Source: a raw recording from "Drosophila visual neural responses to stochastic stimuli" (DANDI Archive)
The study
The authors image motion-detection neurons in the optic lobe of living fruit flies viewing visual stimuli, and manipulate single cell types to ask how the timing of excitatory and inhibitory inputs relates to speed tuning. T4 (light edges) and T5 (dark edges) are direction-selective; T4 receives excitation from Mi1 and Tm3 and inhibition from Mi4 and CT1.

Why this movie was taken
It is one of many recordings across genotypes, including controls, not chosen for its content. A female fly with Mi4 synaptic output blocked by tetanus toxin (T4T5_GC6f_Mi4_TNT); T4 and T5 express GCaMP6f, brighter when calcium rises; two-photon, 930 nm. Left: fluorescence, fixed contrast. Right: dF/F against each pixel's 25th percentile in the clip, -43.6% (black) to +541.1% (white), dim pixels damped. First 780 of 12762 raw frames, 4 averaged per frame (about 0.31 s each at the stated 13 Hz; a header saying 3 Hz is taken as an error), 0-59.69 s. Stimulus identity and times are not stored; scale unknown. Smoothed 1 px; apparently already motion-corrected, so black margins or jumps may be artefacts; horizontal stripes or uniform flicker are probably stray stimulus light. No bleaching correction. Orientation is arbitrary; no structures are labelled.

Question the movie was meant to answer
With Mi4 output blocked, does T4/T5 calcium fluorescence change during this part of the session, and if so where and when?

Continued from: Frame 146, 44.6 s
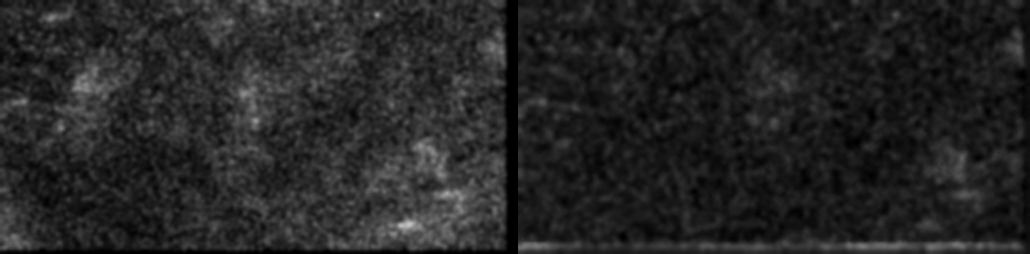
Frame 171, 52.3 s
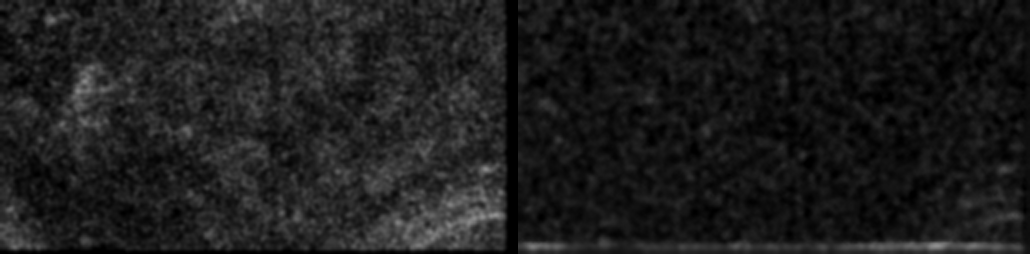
Calcium has probably fallen back to rest in the two groups of T4/T5 neurites that were still active. By 45.8 s the mid-field process and the distant branches have both sunk almost to baseline, while the opposite group is compact again. Had a focus shift alone dimmed the mid-field process at 44.6 s, it should have returned, so calcium clearance is likelier. The uniform background falls steadily from about 44 to 50 s, as if the screen were darkening, yet no travelling response like that at 11 to 13 s or 34 to 36 s accompanies it here.

The remaining change is in a smooth oblique band at the corner farthest from the opposite group, perhaps a bundle of neurites or the edge of a neuropil layer. It builds from about 46 s, is strong at 48.6 and 49.8 s, weakens by 51.1 s and has thinned to faint parallel strands by 52.3 s. The opposite group barely changes shape until 51.7 s, when a few puncta flicker in, so slow or repeated calcium entry is possible. However, the band is bright in raw fluorescence but modest in dF/F, and lies where small sideways shifts matter, so drift of a densely labelled structure is at least as likely.

Most of the population is quiet with Mi4 blocked.

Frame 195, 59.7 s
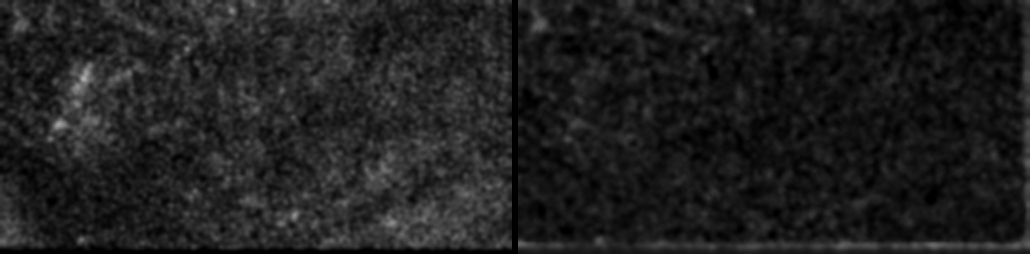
The T4/T5 neurites in this plane stay close to resting calcium to the end of the clip, with no new strong transient. The smooth band at the far corner persists as changing parallel strands to 54.8 s, shows one short oblique segment at 56.0 s with a small dF/F rise, and by 57.2 s has mostly blurred into haze. Its strands rearrange while dF/F stays low, so drift through a densely labelled structure now looks likelier than slow calcium entry, though a small transient at 56.0 s is possible.

Twice, at 52.9 to 53.5 s and 57.2 to 57.8 s, the opposite group becomes ring-like or patchy while puncta, oblique fibres and weak dF/F appear across much of the field, then all of it reverses. The anatomy matches that of the shifts in the first nine seconds, so the brain is visiting the same displaced depth. The background begins to climb again near 59 s, and in the last frame the opposite group rises slightly; a new response may be starting, but one frame cannot show it.

Over this minute with Mi4 blocked, calcium rose in local groups, most convincingly in the two oppositely directed runs at 11.1 to 13.5 s and 34.2 to 35.7 s. Similar runs in two control flies show that they are not caused by losing Mi4, and their presence here shows that such responses survive the block.

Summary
T4 and T5 neurons compute motion direction by combining inputs from neighbouring points of the eye with different delays. Tetanus toxin should silence Mi4, removing one of T4's inhibitory inputs, while GCaMP6f reports calcium in T4 and T5 together.

Most neurites stayed near baseline while small groups brightened. One group was active from 0.3 to 11.1 s. Brain movement to a second depth repeatedly dimmed it, but it stayed raised even there, and at rest later in both planes, so its calcium was probably high. From 11.1 to 13.5 s activity then ran from the opposite group through successive neurites, across about 70% of the field, back into this first territory, where it peaked at 13.2 s and decayed by about 14.8 s. At 34.2 to 35.7 s a second run travelled the other way and ended in the opposite group and a nearby arch.

Both runs coincided with a rise of the uniform background, probably stray light from a brightening screen, and two control flies show runs at the same times with the same reversal. A light edge sweeping one way and then back, exciting mainly T4, is the simplest explanation. A weaker bout at 23.4 to 24.0 s, as the background fell, may be a dark-edge response through T5. A broad band at 28 to 32 s and separate groups from 36 to 45 s had slower courses and unclear causes. The clip ends quiet apart from movement and drift.

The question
Yes: T4/T5 calcium fluorescence changes with Mi4 output blocked, most convincingly in the two travelling runs, at 11.1 to 13.5 s and 34.2 to 35.7 s, and more weakly at 23.4 to 24.0 s. Changes at 2.5, 53.2 and 57.5 s, when unrelated structures appear together and then reverse, are mostly movement. Most neurites remain quiet, so no sustained, population-wide excitation is visible. The shared timing across flies makes the runs very probably stimulus-driven, though the stimulus itself is not recorded. Their timing, order and fast decay resemble the controls, so the movie shows responses that persist despite the block. It cannot show whether their strength or speed tuning changed, because each plane cuts different neurites and T4 and T5 are not separated.

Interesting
1. The two runs went in opposite directions along partly different neurites. Terminals or dendrites of T4 subtypes with opposite preferred directions could do this. Confidence is high for the reversal, moderate for a light edge, low for the subtypes. Known light and dark edges in four directions, with T4 and T5 labelled separately, would test it.

2. Events ended at different speeds: the 13.2 s peak fell to about a fifth within 0.6 s, much as in controls, but the arch took about two seconds and the distant cluster of 37.8 s about three, with a rebound. Continued input could prolong calcium, but drift could mimic this. Confidence is low. Motion-corrected decay times after brief flashes, in Mi4-blocked and control flies, would help.

3. Some neurites, such as the opposite group's upper limb around 14-16 s, were bright but had low dF/F. They probably contain more GCaMP6f or hold higher resting calcium. The pattern is fairly clear, its cause is not. A co-expressed red protein would correct for expression, and lifetime imaging with a suitable calcium sensor could measure resting calcium.

